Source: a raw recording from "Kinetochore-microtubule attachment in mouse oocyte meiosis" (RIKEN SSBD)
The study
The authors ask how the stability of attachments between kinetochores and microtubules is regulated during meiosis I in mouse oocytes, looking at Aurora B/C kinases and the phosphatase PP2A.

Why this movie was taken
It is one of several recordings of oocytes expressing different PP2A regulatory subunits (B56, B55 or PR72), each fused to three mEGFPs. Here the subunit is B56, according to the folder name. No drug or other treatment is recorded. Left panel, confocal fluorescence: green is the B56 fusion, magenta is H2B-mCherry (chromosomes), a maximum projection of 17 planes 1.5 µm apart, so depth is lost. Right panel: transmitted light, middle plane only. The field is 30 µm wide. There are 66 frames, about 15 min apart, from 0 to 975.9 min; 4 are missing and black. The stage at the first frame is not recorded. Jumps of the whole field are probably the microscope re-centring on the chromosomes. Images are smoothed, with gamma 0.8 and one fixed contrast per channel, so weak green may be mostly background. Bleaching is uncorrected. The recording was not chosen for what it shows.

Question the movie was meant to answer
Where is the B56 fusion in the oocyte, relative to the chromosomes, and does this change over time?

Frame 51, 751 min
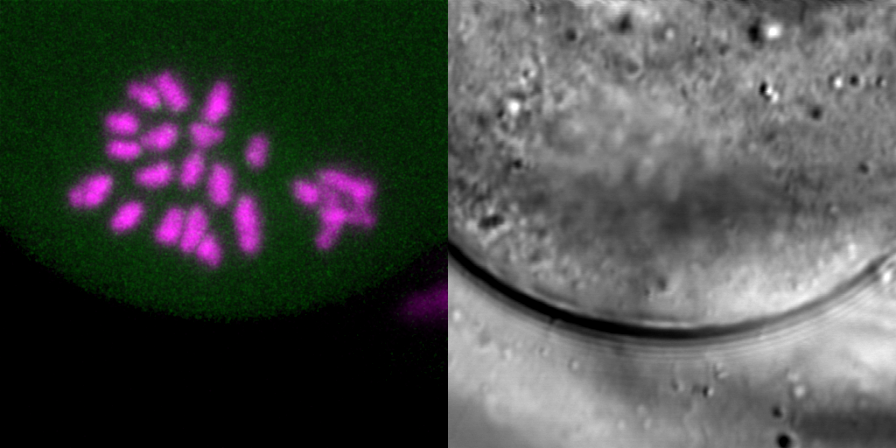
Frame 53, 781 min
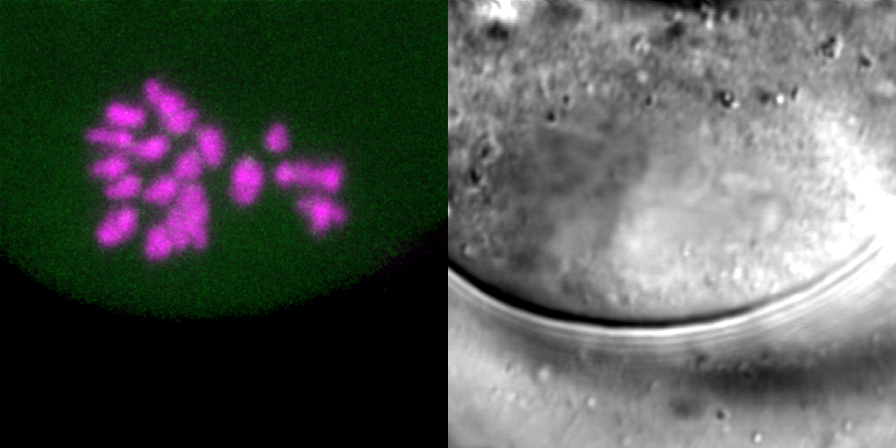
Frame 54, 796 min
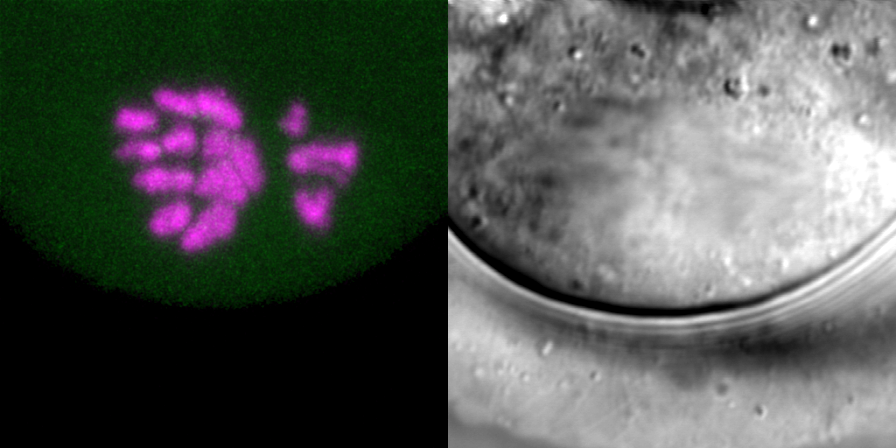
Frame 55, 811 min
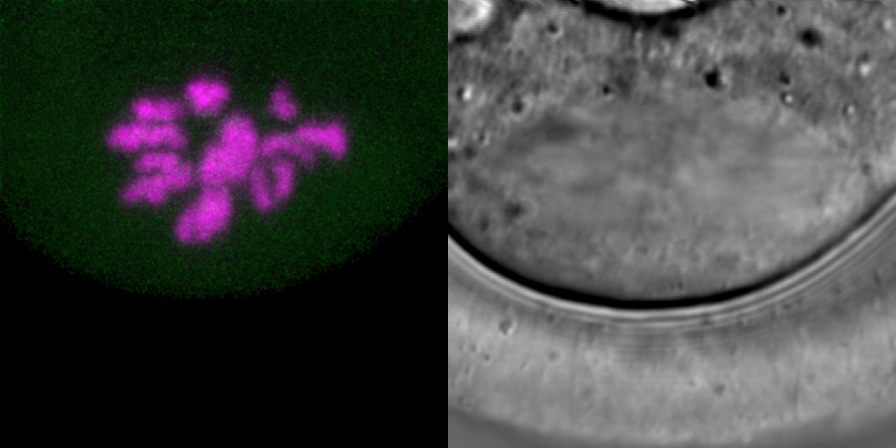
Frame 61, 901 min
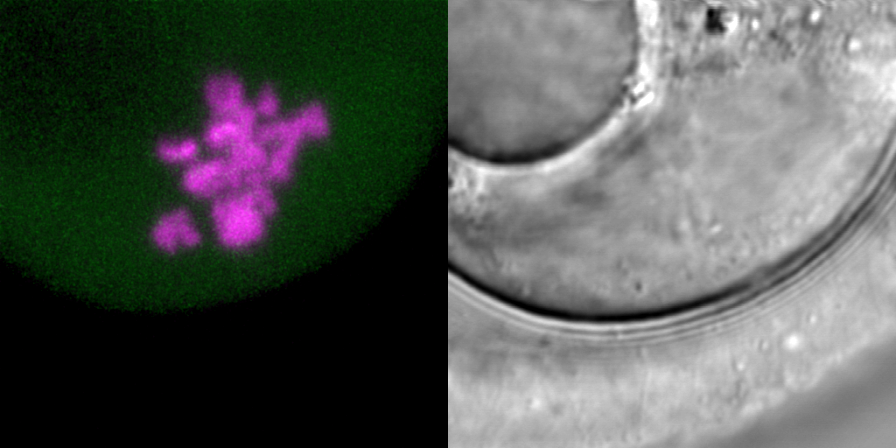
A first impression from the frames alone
One V-shaped body parts into two slender rods: possible early separation of sister chromatids. Frames: a compact lobed body (781 min) becomes heart-shaped (796), then a V joined at one end (811), then two parallel, thin, dim rods with a clear gap (826). They still look slender beside the other chromosomes at 856. Inference: the end-joined shape and reduced thickness and H2B fit one sister pair losing cohesion as well as my earlier reading of two chromosomes. Established knowledge: centromeric PP2A-B56 protects cohesin, so loss of cohesion would be notable while B56 foci are present on the chromosomes. Free chromatids could not biorient, which might help explain the unsettled congression. Two overlapping chromosomes turning apart remain a real alternative.

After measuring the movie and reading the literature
One egg chromosome appears to split into halves
In one mouse egg, one V-shaped chromosome body came apart between two consecutive views into two thin rods, each with roughly half to two thirds of the DNA-marker signal expected for a whole chromosome of its length, but whether its two copies truly lost their link could not be tested.

The decisive tests could not be run: there is no centromere marker, no raw z-stack, no chromosome spread and no control egg in resolved meiosis II. What follows is 1 body in 1 egg.

After the first division a mouse egg holds 20 chromosomes, each of two sister chromatids joined near the centromere. Mouse chromosomes are telocentric, so a V is an ordinary shape for such a pair (established knowledge). Here individual meiosis II chromosomes are resolved from about 690 min. I counted 17 main-group bodies in 4 of 4 frames, and a side group of three in frame 48, one of them already V-shaped at 691-706 min. So the V is not new at 811 min.

Its parting is seen. One body at 781-796 min becomes a V at 811 and two rods at 826 min. Signal is 739 and 731 before, 743 and 704 after, in nearly equal shares. Signal per length is 8.2-9.7 against 12-14 for a thick rod beside them and about 16 for earlier whole chromosomes, or 0.46-0.60 of expected, 0.55-0.72 after correction. At 826 min the gap falls to 35% of the dimmer rod at 2.26 um, and a two-rod model needs little bridge.

Several measurements go against a simple split. The side group rises from 2.9-3.4 to 4.0-4.1 chromosome equivalents in frames 55-56, the corrected sum rises 14-22% (computed), the rods differ in length, and the gap is clear in one frame, narrowing again afterwards. A small body and a bent strand are also low in signal per length.

Projection matters. A maximum projection keeps the brightest plane, not the sum, so overlapping bodies are under-counted, and a faint link or a difference in depth is hidden; it could make two overlapping chromosomes look like one. It does not readily make a whole chromosome look thin and dim without broadening. Smoothing could hide a fine link, and 15 min steps could hide an exchange of identity.

I favour sisters of one chromosome (0.63), with complete release (0.33) and a tethered pair (0.30) about equal: sister centromeres normally stand 1.6 um apart, and stretched chromosomes can lack visible H2B. Loss of cohesion, its cause and any link to B56 are untested.

No clear repeat was found in 0 of 5 other movies; L12 is suggestive. The nearest opened paper shows live sister separation in mouse eggs after Rec8 depletion, and it occurs in 8% of young control eggs. The source paper was not found; its abstract does not mention this.

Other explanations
(a) Still-tethered or ordinary bioriented dyad with splayed arms, about 0.30 (part of the 0.63). For: rods stay paired at 1.5-2.3 um, near the 1.6 +/- 0.2 um between sister centromeres in normal meiosis II (PMC6680117); meiosis I bivalents can lack visible H2B and perhaps stay linked (PMC4507009). Against: frame 56 needs little bridge.
(b) Two whole, overlapping chromosomes turning apart, about 0.18. For: projection; side group at 4.0-4.1 equivalents in frames 55-56; corrected sum rises; a small body shows that low signal per length occurs elsewhere. Against: the count would be 21; mass is low for rods 2.6-3.2 um long.
(c) Identity mix-up between frames 54 and 55 with the neighbouring thin strand, about 0.15. For: contact, one 15 min step, strand equally thin (9.2). Against: uncorrected total of the V body is conserved.
(d) Imaging or display artefact, about 0.04. For: smoothing, one plane sum lost. Against: same-frame thick rod, widths, few saturated pixels (145 in frame 53, 14 or fewer in 55-58).

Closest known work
PMC9858517 (opened, passages), the nearest: live H2B imaging of metaphase II mouse eggs in which sisters separate and scatter after partial Rec8 depletion. Same: live separation of sisters in meiosis II arrest. Differs: induced, 5 min steps, 3D. Left as new here: at most one apparent, uninduced example in an egg with a B56 fusion.
PMC5454377 (opened, passages): premature sister separation in 63% of old and 8% of young control eggs, fixed, with CREST staining. Shows that it occurs without a B56 fusion.
PMC8967304 (opened, passages): post-ovulatory ageing lowers PP2A and raises phosphorylated REC8; no live splitting in the passages read.
PMC4507009 (opened, passages): live sister predivision and hyperstretching in meiosis I of aged mice; different division.
PMC6680117 (opened, passages): normal meiosis II timing and centromere distances.
PMC3149067 (not opened, abstract): loss of cohesion in extended mitotic metaphase.
PMC12618256 (not opened, abstract opening): REC8 degradation in live mouse oocytes.

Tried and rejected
B56-mEGFP foci as centromere marks: visible on many chromosomes, including the side group, in frames 49-53, too weak and blurred on the rods in 55-58 to count. Masses from frames 57-58 as whole-rod values: rods merge with neighbours. Following the rods after frame 58: overlap. H2B amount alone: chromosome sizes vary too much, so signal per length was used. My first draft gave the side group as 2.9-3.2 equivalents; all frames give 2.9-3.4 in 49-54 and 4.0-4.1 in 55-56, and the probability was lowered.

